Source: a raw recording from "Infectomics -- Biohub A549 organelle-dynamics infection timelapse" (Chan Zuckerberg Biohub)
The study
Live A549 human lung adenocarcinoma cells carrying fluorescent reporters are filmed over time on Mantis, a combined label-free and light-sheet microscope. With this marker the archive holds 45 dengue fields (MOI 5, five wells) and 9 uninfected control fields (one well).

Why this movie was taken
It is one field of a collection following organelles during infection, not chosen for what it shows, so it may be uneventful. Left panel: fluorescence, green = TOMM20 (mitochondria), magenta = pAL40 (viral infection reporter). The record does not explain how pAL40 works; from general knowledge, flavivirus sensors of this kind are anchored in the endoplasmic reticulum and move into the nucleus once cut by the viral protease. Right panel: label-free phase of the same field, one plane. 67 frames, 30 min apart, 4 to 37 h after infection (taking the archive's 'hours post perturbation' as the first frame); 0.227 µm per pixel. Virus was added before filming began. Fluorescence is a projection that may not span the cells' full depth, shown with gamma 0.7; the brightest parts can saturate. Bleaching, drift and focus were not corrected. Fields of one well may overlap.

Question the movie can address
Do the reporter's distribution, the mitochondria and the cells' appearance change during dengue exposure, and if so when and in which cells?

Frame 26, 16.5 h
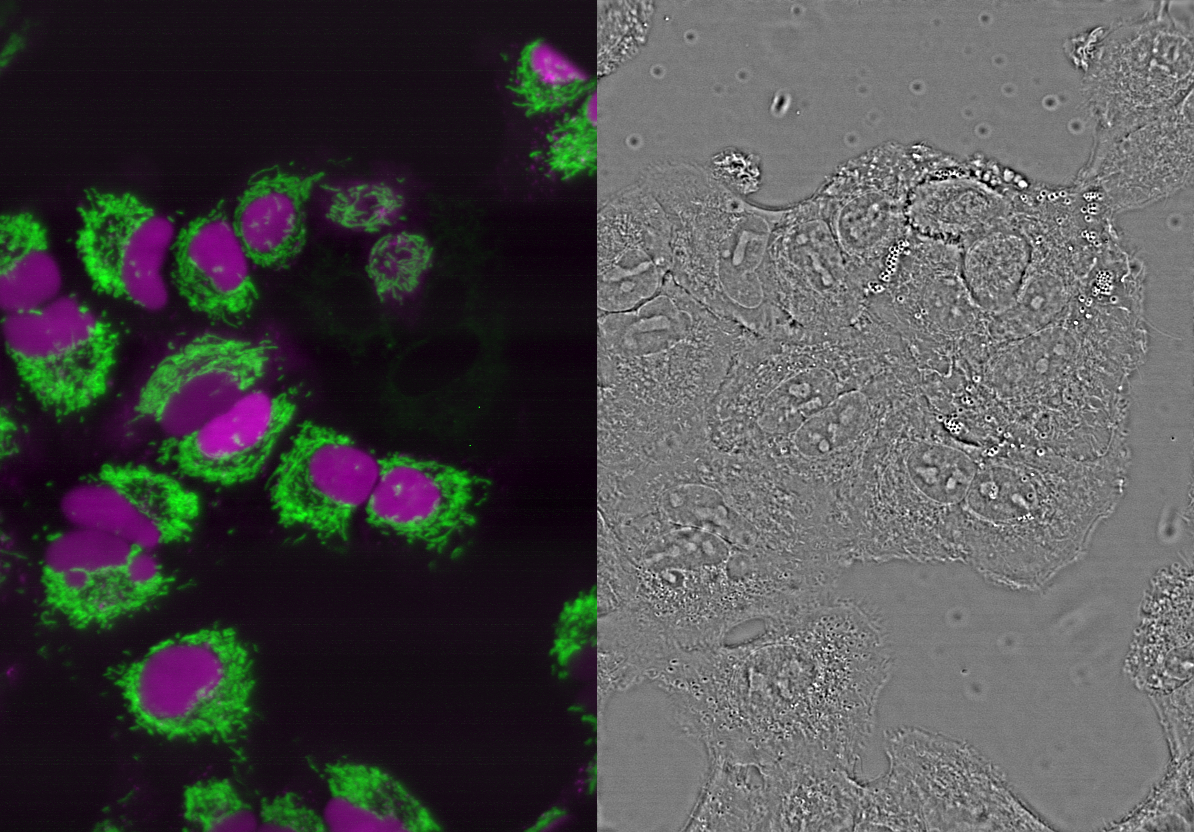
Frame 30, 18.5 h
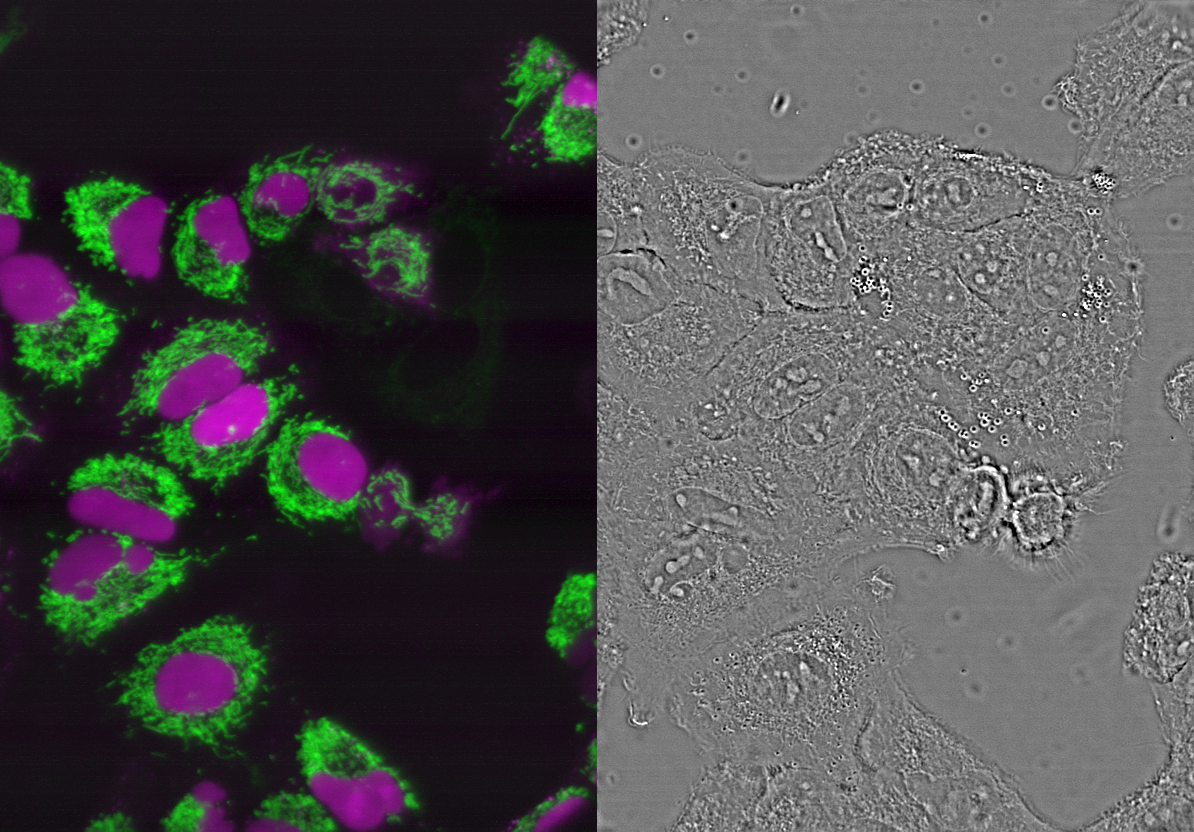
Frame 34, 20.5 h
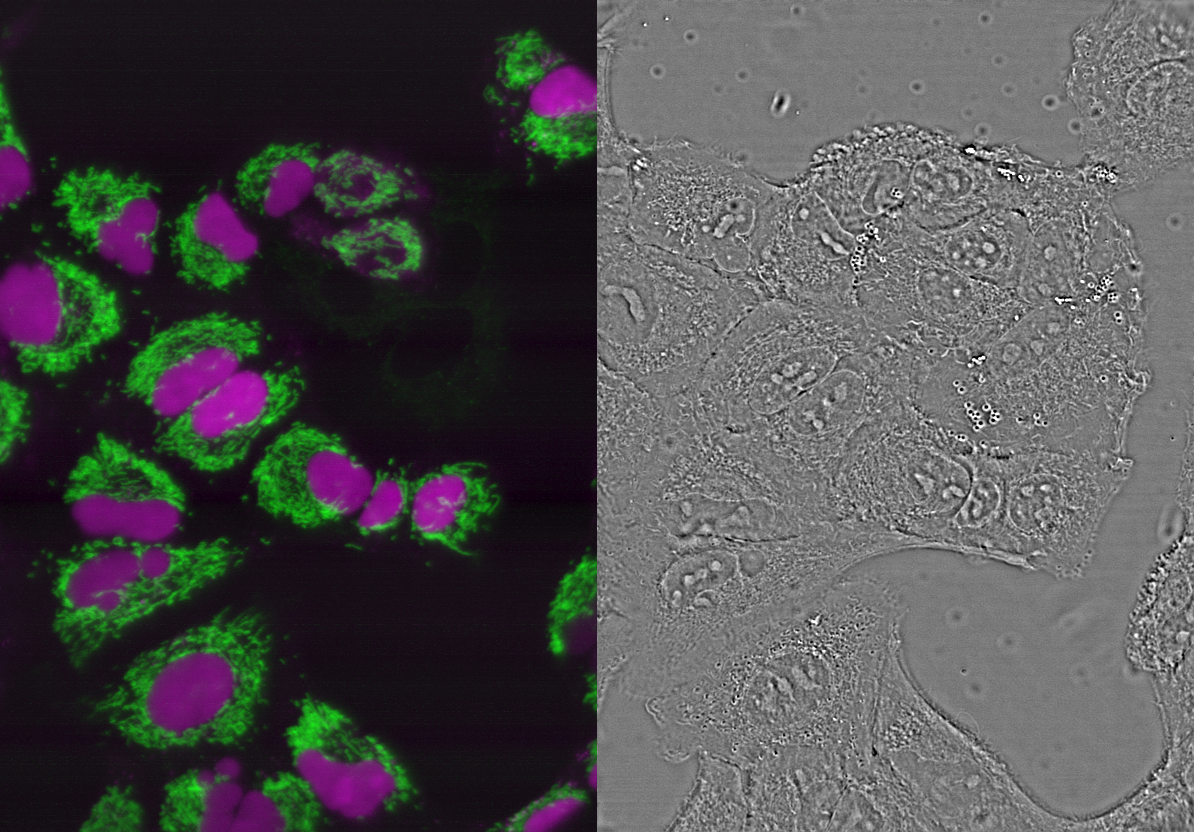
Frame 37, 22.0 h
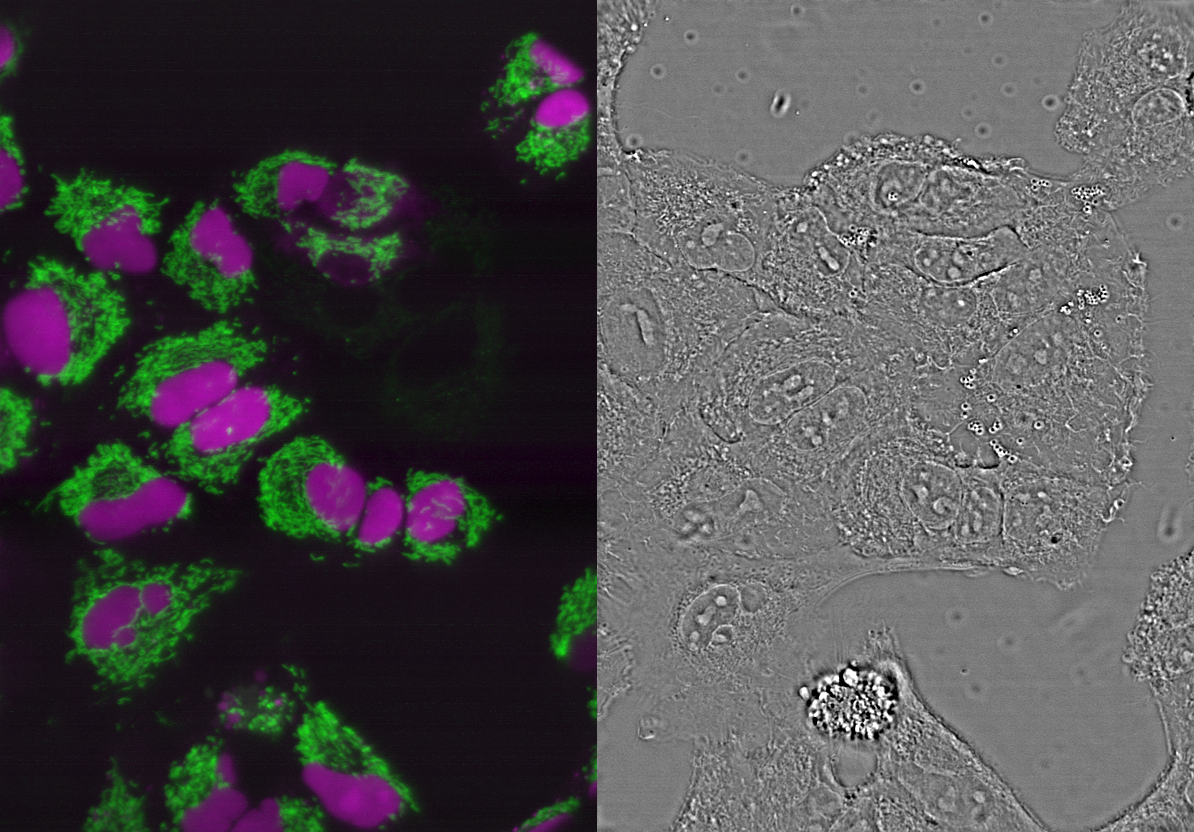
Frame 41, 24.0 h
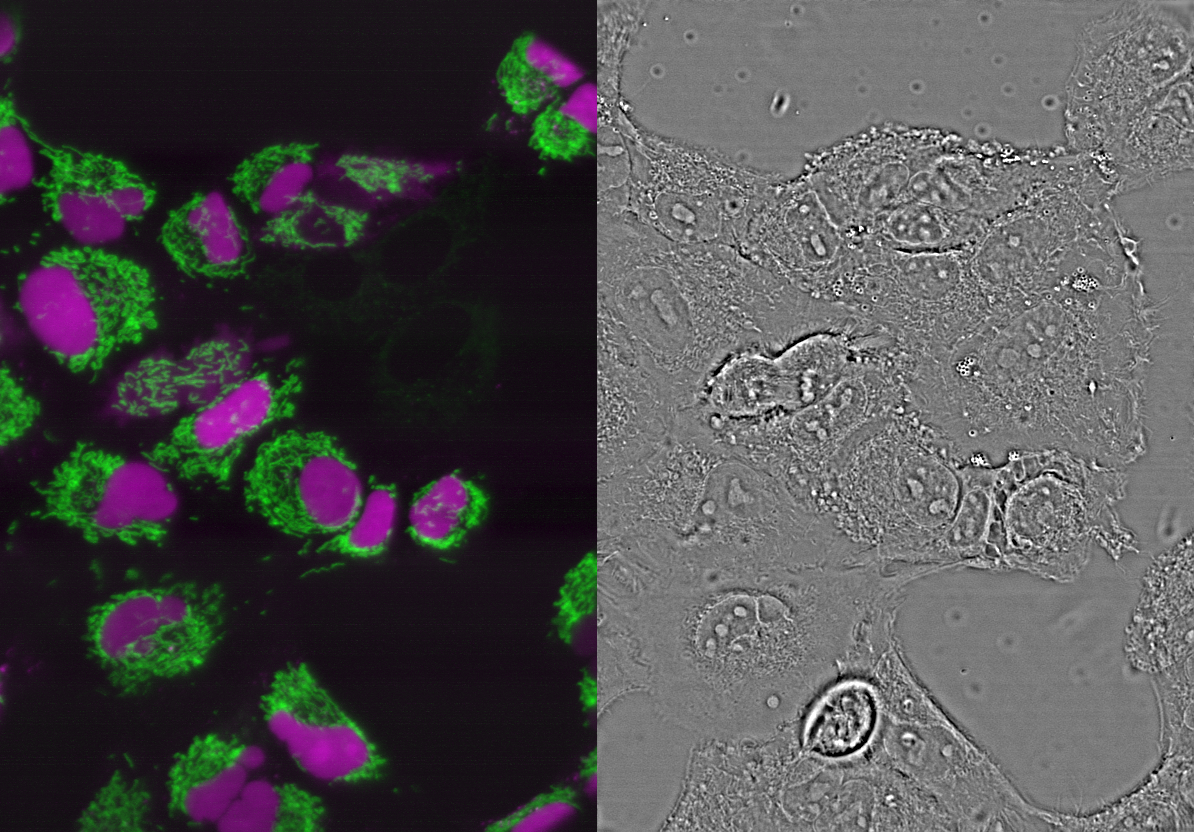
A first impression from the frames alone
A reporter-expressing lineage keeps pAL40 out of its nuclei for over 20 h after division, among positive and dying neighbours. Seen: the mother has a dark nucleus in reporter-containing cytoplasm, divides at 16 to 16.5 h, and both daughters re-form dark nuclei that stay unfilled to 37 h. Other daughters refill within about half an hour to an hour of division, so a re-import delay cannot explain it. Inference: the mother was never productively infected, or this lineage restrains translation or replication. Because the state passes to both daughters, it looks set before mitosis. Both daughters survive to the end with dense mitochondrial networks.

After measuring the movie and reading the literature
One cell family stays reporter-negative through division during dengue
In one dengue-exposed dish a lung cell and both its daughters never filled their nuclei with the infection reporter, from 4 to 37 hours, while most neighbours did; whether they were uninfected or resistant is untested, and similar negative cells occur in other wells.

What cannot be tested comes first. The archive has no stain for viral protein, viral RNA or interferon response, and no test that this lineage's reporter can be cut. So the cause of the negative state is inferred; only the state itself is seen.

The observation holds for one lineage. The uppermost right cell of the island has a reporter-excluding nucleus, rounds up at 16.0 h and is two cells at 16.5 h; 2 of 2 daughters remain unfilled to 37 h. In 30 of 30 readings after division their nuclear signal is 27-87 linear units, against 223-347 in 9 of 9 readings of a positive neighbour. One daughter is overlain by a positive cell for about five hours; when that cell dies the dark-nucleus cell is still there, so its identity rests on continuity.

The result is not a perfect zero. Six of the 30 nuclear/cytoplasmic ratios are 0.91-1.15, and the lower daughter's final 0.80 is higher than 14 of 16 control readings. Projection of cytoplasm over a thin, stretched nucleus could do this; so could faint entry. Projection could hide weak entry but not filling like the neighbours'. Slow re-import after mitosis is not the reason: 2 of 2 positive neighbours refill within 0.5-1 h.

The state is not special to this family. A third dark cell is present at the left edge, and fields in wells B4 and B3 keep about five and six; B2 was uninformative. In B4 another mother divides near 12 h and both daughters are dark at 37 h. Thus I have two negative sister pairs. Divisions giving two positive daughters also occur, but their mothers may already have been filling, and I made no full census. The first reader's 'set before mitosis' is therefore allowed, not shown.

The simplest explanation (about 70%) is that this lineage was not productively infected. Nominal MOI 5 argues against chance escape, so effective MOI was lower or some cells resist (restriction, about 18%; uncut or dim reporter, about 9%). Survival does not settle it: in B3, cells in a dark-nucleus cluster die without evident filling.

There is no source paper. The nearest paper opened, PMC5850402, shows translocation-negative A549 cells persisting and usually surviving in Zika-infected culture. PMC9640912 shows dengue translocation in U2OS. What is left as new is a dengue example followed through one division. My searches found no sister-cell study in flavivirus infection, but they were few. A blinded sister-outcome count across the 45 dengue fields would be the next step.

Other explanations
1. Intrinsic or interferon-induced restriction: about 18%. For: long negativity among positive neighbours; both known negative pairs are concordant. Against or missing: no ISG or viral stain; concordance is equally expected if uninfected mothers give uninfected daughters.
2. Infected, but reporter not cut, not imported, or too dim: about 9%. Against: cytoplasmic pool about 100 units at division and 44-51 at 37 h, so full release should be visible. Not excluded: cleavability in this lineage was not and cannot be tested here; slow or partial cleavage could give the near-1 ratios.
3. Tracking, projection or focus artefact: about 3%. The projection may miss depth and lays cytoplasm over nuclei, which can raise the ratio (likely source of near-1 readings) and could hide a weak nuclear signal; it would not hide filling several-fold brighter. 8-bit gamma data limit accuracy at low signal. No averaging was applied by me beyond ROI medians.
4. Delayed re-import after mitosis: excluded as a sufficient cause by 0.5-1 h refilling in 2 of 2 neighbours versus none in 20.5 h.

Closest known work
PMC5850402 (opened, passages read): nearest. A549 cells with an ER-tethered NLS-GFP protease reporter filmed with Zika at MOI 10. Same: translocation in infected cells, none in mock, negative cells persist and usually survive (under 10% dead by 40 h versus about 80% of positives). Left as new: dengue, and following one negative lineage through mitosis; the passages read do not do this.
PMC9640912 (opened, passages read): FlavER reporter, dengue in U2OS, nuclear signal from about 8 h, none in mock; no lineage outcomes in the passages read.
PMC5697845 (not opened): dengue protease biosensor using nuclear translocation.
PMC9682998 (not opened): interferon-protected bystander A549 cells, RSV/influenza.
PMC6039982 (not opened): A549 pedigree correlations under a toxin, no virus.

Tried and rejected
Sister concordance as evidence of inheritance: 4 of 4 noticed pairs agree (2 negative, 2-daughter positive outcomes in the other 2-3 divisions seen), but no complete census was made and mothers of positive pairs may already have been filling (B4 frame 10 nuclei are intermediate; main-field mother at 7.5 h likewise), so this is dropped as support. Automatic counting of filled nuclei rises from 3-6 to about 14-19 at the end in dengue fields but gives 0-8 false hits in controls, so it is not used. Ring ratios for positive nuclei are depressed where the ring catches adjacent nuclei; absolute nuclear values were used as a check. Two adjacent dark cells at mid-right in B4 could be sisters; not resolved. Cytoplasmic reporter decline was not interpreted because control signal also falls.

